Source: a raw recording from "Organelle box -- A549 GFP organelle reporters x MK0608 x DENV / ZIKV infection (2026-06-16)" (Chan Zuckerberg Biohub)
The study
Live human lung adenocarcinoma cells (A549), each well carrying one GFP organelle marker and one mCherry virus reporter, were filmed with or without dengue or Zika virus, and with MK-0608 (an inhibitor of viral genome replication) or its solvent DMSO.

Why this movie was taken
It is one of 16 fields from well D4 (Zika virus plus 30 µM MK-0608), part of a collection that also has Zika plus DMSO and uninfected wells with either treatment. Fields of one well may overlap and are not independent replicates. Top left: GFP-SEC61B, marking endoplasmic reticulum (maximum projection, perhaps not the whole cell depth). Top right: label-free phase, one plane. Bottom left: mCherry reporter pAL17, a Zika translocation sensor; from general knowledge, such sensors are ER-anchored and designed to move into the nucleus when cut by viral protease. Bottom right: merge, GFP green, mCherry magenta. Only 4 frames, at 0, 6, 12 and 18 h after the first, which came a few hours after virus was added; dose not given. Scale 0.353 µm per pixel. Contrast is fixed, gamma 0.7; bright parts can saturate. No bleaching, drift or focus correction. Cells may move, divide or detach unseen between frames.

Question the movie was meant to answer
In a Zika-infected well treated with MK-0608, do the sensor's location, the ER marker and the cells change over 18 h, and if so how?

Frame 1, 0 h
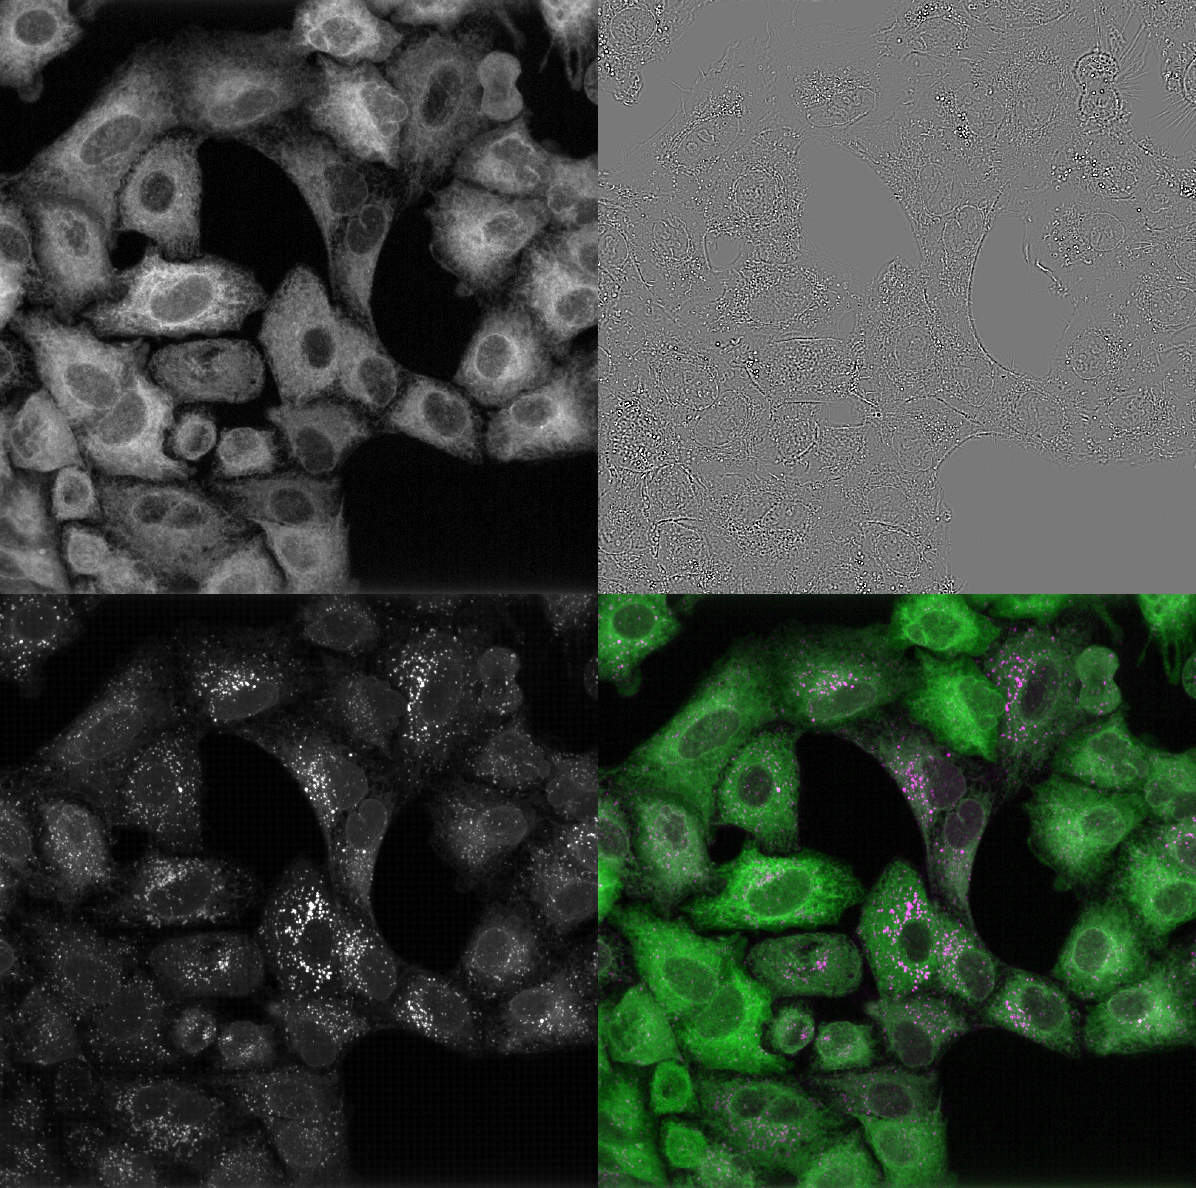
These A549 lung epithelial cells are the host that Zika must convert. The viral genome is translated at the ER into a polyprotein that the viral NS2B-NS3 protease and host enzymes cut, and new RNA is copied in remodelled ER membrane. SEC61B, a subunit of the ER translocon, marks that membrane. A sensor of this kind is normally held at the ER until viral protease frees its mCherry to enter the nucleus. MK-0608, a nucleoside analogue, should block RNA copying by the viral polymerase but not translation of incoming genomes, so protease should stay scarce if the drug holds.

At this start, the cells look largely intact and spread in a patchy layer. SEC61B fills the cytoplasm as a fine network and outlines the nuclei, with no obvious collapse into one perinuclear mass, although its level varies between cells. One rounded, dumbbell-shaped cell is probably finishing division. The sensor shows a weak ER-like haze, nuclear rims and many puncta, often clustered beside the nucleus. These puncta are probably lysosomes or aggregates holding acid-resistant mCherry, not evidence of cleavage. No nucleus stands out as strongly sensor-filled; faint nuclear signal in some could be ER above or below, blended by projection if the sensor was projected too. Infection therefore cannot be assigned to any cell yet.

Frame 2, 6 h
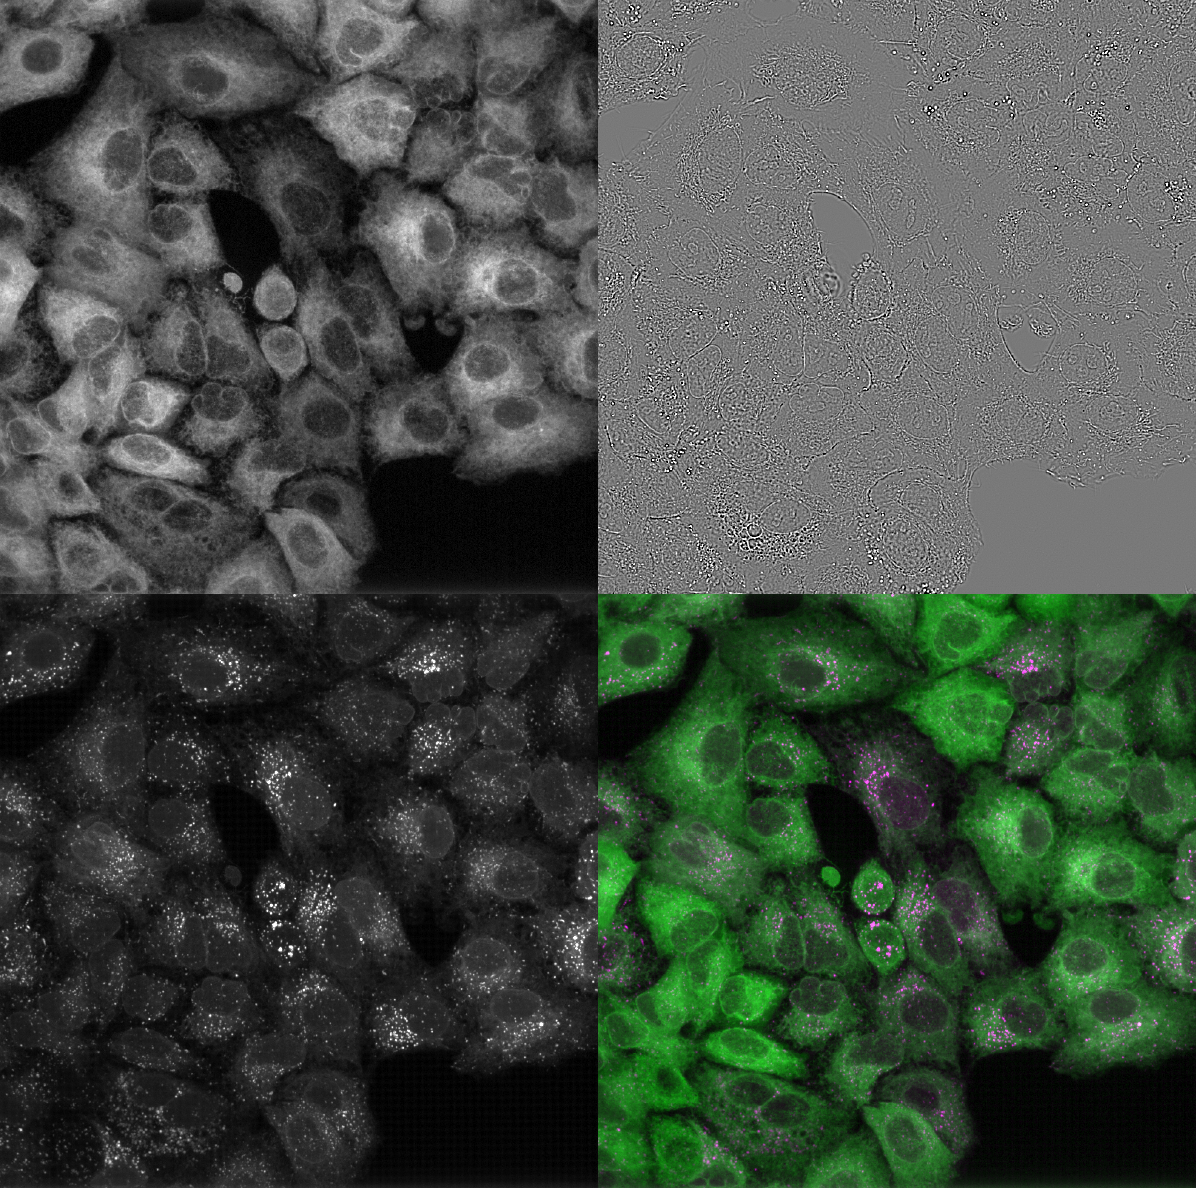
The cells are still growing and spreading, with no clear sign that Zika has taken over their ER. They have closed much of the two central gaps, by spreading, migration and probably division. Two small, rounded neighbours beside the remaining gap share large sensor puncta and dense SEC61B, so they are probably new daughters, perhaps of the punctum-rich cell seen nearby at 0 h; the six-hour step hides the division itself. A small SEC61B-positive body beside them could be a shed fragment or a dying cell.

SEC61B remains a network around the nuclei without a new perinuclear mass. The sensor still sits mainly in puncta and faint haze. A few SEC61B-poor cells have weakly sensor-tinted nuclei, but one in this area looked similar at 0 h, so this is not convincing cleavage. Scarce protease fits MK-0608 blocking replication, but uninfected cells or an early stage of infection would look the same.

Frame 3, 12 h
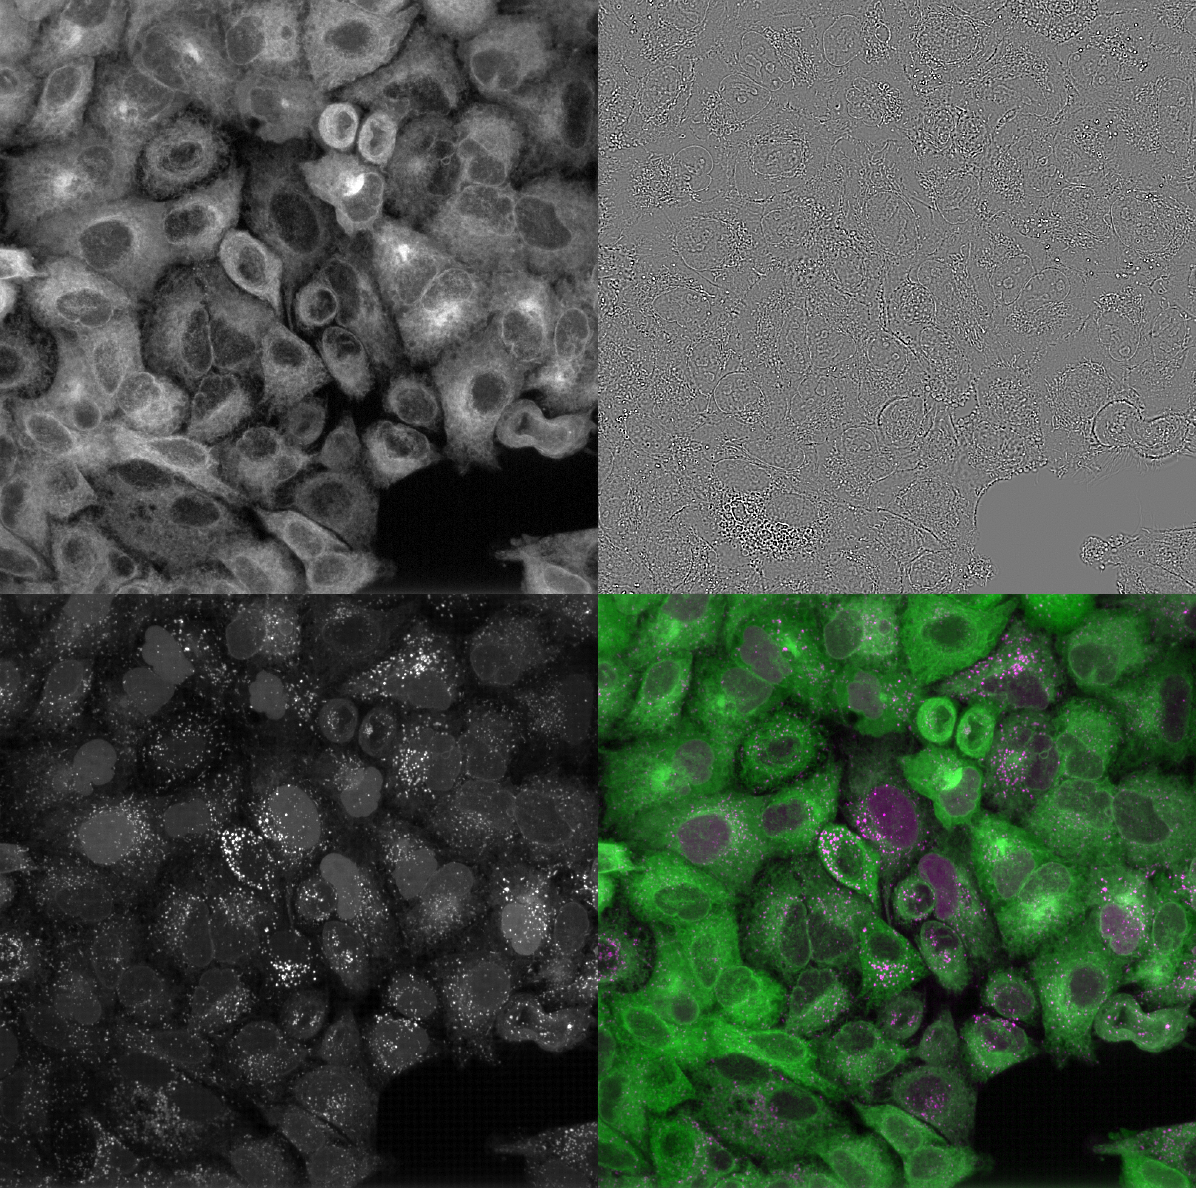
Zika now appears to be producing active protease in a subset of these cells despite MK-0608. Roughly ten nuclei have filled smoothly with the sensor, as expected if NS2B-NS3 cuts it from its ER anchor, while most others remain dark or faint. Two of the strongest seem to belong to the SEC61B-poor cells with tinted nuclei at 6 h. That tint had risen since 0 h about as much as the general haze, whereas their nuclear signal has since nearly doubled, so conversion probably came after 6 h.

Several cells, many with sensor-filled nuclei, have also gathered SEC61B into a dense mass beside the nucleus, where the network was diffuse before. In other Zika infections, such dense perinuclear ER holds the replication sites [PMC7708840]. The pairing argues against leakage alone, though the two SEC61B-poor cells lack a clear mass. Uninfected wells show no comparable wave of filling.

Probably the MK-0608 block is incomplete: the same nucleoside needed about 15 to 60 µM, depending on the assay, to halve Zika's effects in A549 cells [PMC9431523]. Two Zika fields in DMSO had at least twice the filled nuclear area by now, which suggests slowing.

The layer remains viable: the central gaps have closed, and a rounded pair and a dumbbell-shaped cell suggest continuing division.

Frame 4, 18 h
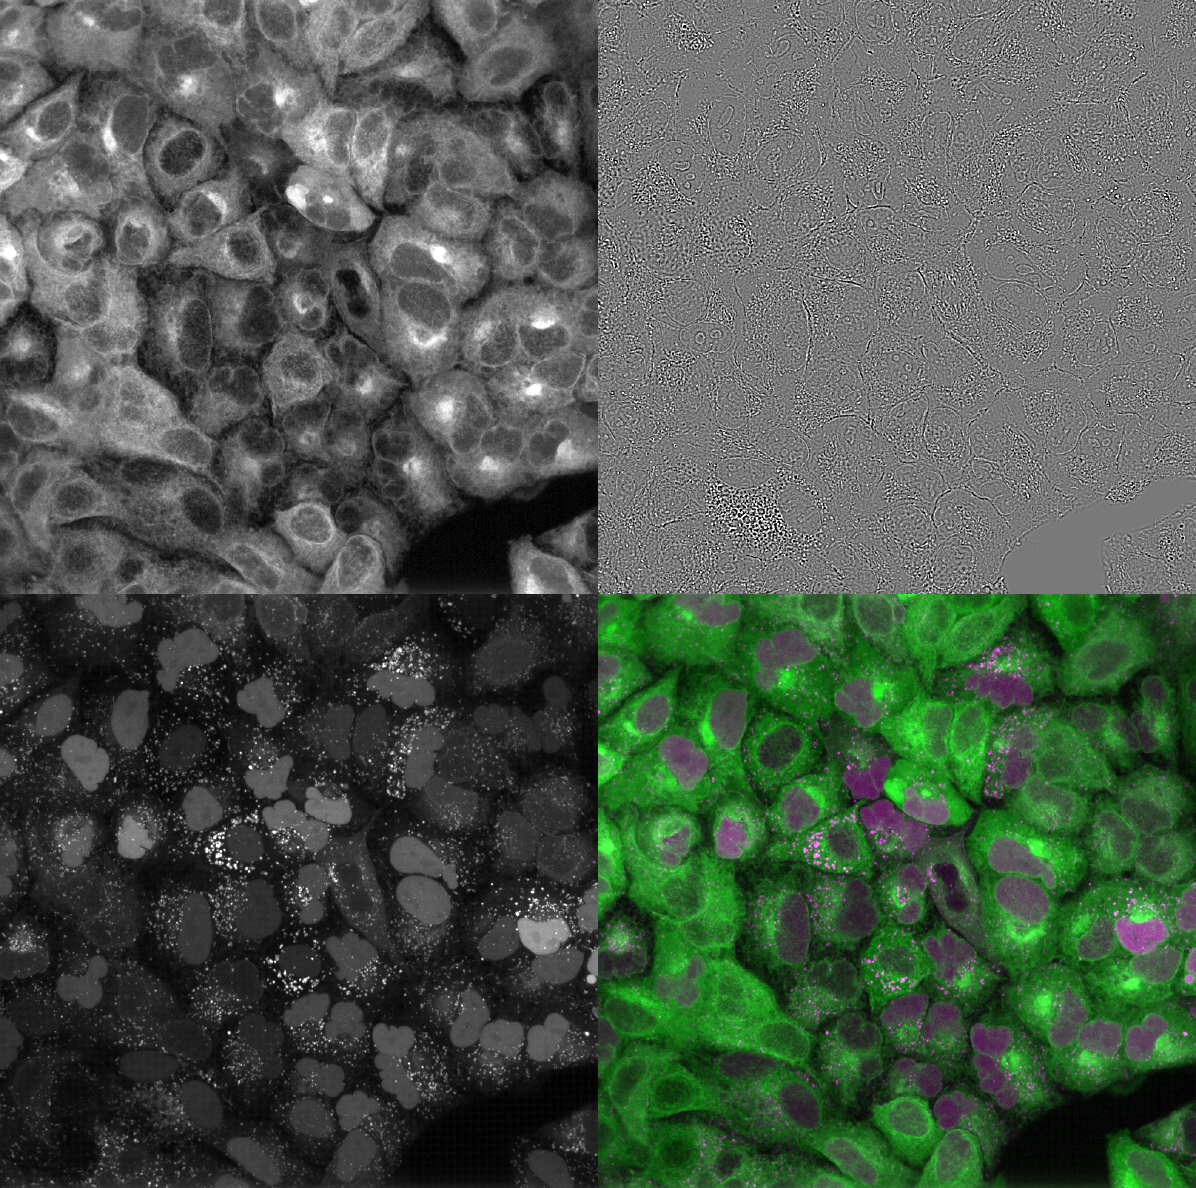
Zika has now converted much of this field despite MK-0608: sensor-filled nuclei have risen from about ten to probably thirty or more, so viral protease is active across neighbouring cells rather than in a few. Around many filled nuclei the ER haze and nuclear rim of sensor have faded, as expected if the anchored pool is being cut; the puncta persist. The spread could reflect slower infections maturing or new virus from the first cells; six-hour steps cannot separate these.

The ER has reorganised along with this. Many cells now hold a compact SEC61B mass beside the nucleus, often set in the hollow of a kidney-shaped or lobed nucleus. Lobed nuclei were present at 0 h and occur in uninfected wells, so the mass may deform the nucleus or simply occupy an existing notch. In other Zika infections, microtubules and the centrosome gather at this ER compartment [PMC8699624] and could press on the nucleus. Some SEC61B-poor cells with strong nuclear sensor now show a modest ER focus too, weakening my earlier mismatch.

Other cells keep dark or faint nuclei and a diffuse network, so infection remains asynchronous. The layer has not visibly collapsed, and the remaining gap has narrowed. Replication evidently was not fully blocked. Two DMSO fields examined reached more filling earlier and slightly more at this time, so MK-0608 probably delayed conversion, although one well of each cannot prove it.

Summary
Zika translates its genome at the ER, where NS2B-NS3 protease cuts the viral polyprotein and membranes are remodelled into replication sites. MK-0608 should stop RNA copying, keeping protease scarce. The sensor should report protease by releasing mCherry from the ER into the nucleus.

At 0 and 6 h the cells looked little affected. SEC61B formed a diffuse network, the sensor lay in puncta and faint haze, and the cells spread into the gaps. By 12 h roughly ten nuclei had filled smoothly with sensor, and several cells had gathered SEC61B beside the nucleus. By 18 h probably thirty or more nuclei were filled, the ER haze of sensor had faded around many of them, and many compact ER masses sat in the hollows of lobed nuclei. Other cells kept dark or faint nuclei and diffuse ER, so conversion was asynchronous. The layer stayed largely confluent, and rounded pairs and dumbbell-shaped cells suggest division until at least 12 h. Infection probably progressed despite the drug, but later than without it.

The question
Yes, all three changed, mainly after 6 h. The sensor moved from ER haze at 0 and 6 h to some nuclei at 12 h and many at 18 h, while the puncta persisted. SEC61B condensed beside the nucleus in several cells at 12 h and many at 18 h. The cells crowded and closed gaps without visible collapse of the layer.

The movie shows clearly that these changes occurred, and control fields help to explain them. Uninfected fields with MK-0608 or DMSO crowded and kept their puncta but showed no comparable wave of filled nuclei or compact ER masses, so drug, crowding or leakage alone are unlikely causes. Two Zika fields in DMSO had at least twice the filled nuclear area at 12 h but only slightly more at 18 h, and a second drug-treated field lagged further, which suggests that MK-0608 delayed conversion rather than prevented it. In A549 cells the same nucleoside needed about 15 to 60 µM, depending on the assay, for half inhibition [PMC9431523], so a partial block at 30 µM is plausible. The comparison rests on one well per condition, and nothing here labels viral RNA or protein.

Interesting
1. Lobed nuclei curve around the ER masses at 18 h. The replication compartment, or cytoskeleton gathered around it, may be deforming them. The pairing is clear, the cause uncertain: nuclei were already lobed in some cells at 0 h and in uninfected wells, so masses may settle into existing notches. Filming every 15 minutes with tubulin and lamin markers, with and without nocodazole, would show the order and test the mechanism.

2. Some SEC61B-poor cells had strong nuclear sensor but only modest ER foci. Protease may precede ER condensation, or low marker expression may hide it. Confidence is low. Tracking cells, then staining NS3, double-stranded RNA and an endogenous ER protein, would separate these.

3. Two punctum-rich cells had dark nuclei at 12 h beside converted neighbours. By 18 h their nuclear signal had risen roughly twofold but remained well below that of strongly filled nuclei. They may be the pair from 6 h, sisters infected late, or cells diverting sensor into lysosomes. Identity and cause are guesses. Lineage tracking, LAMP1 staining and viral RNA detection would test this.

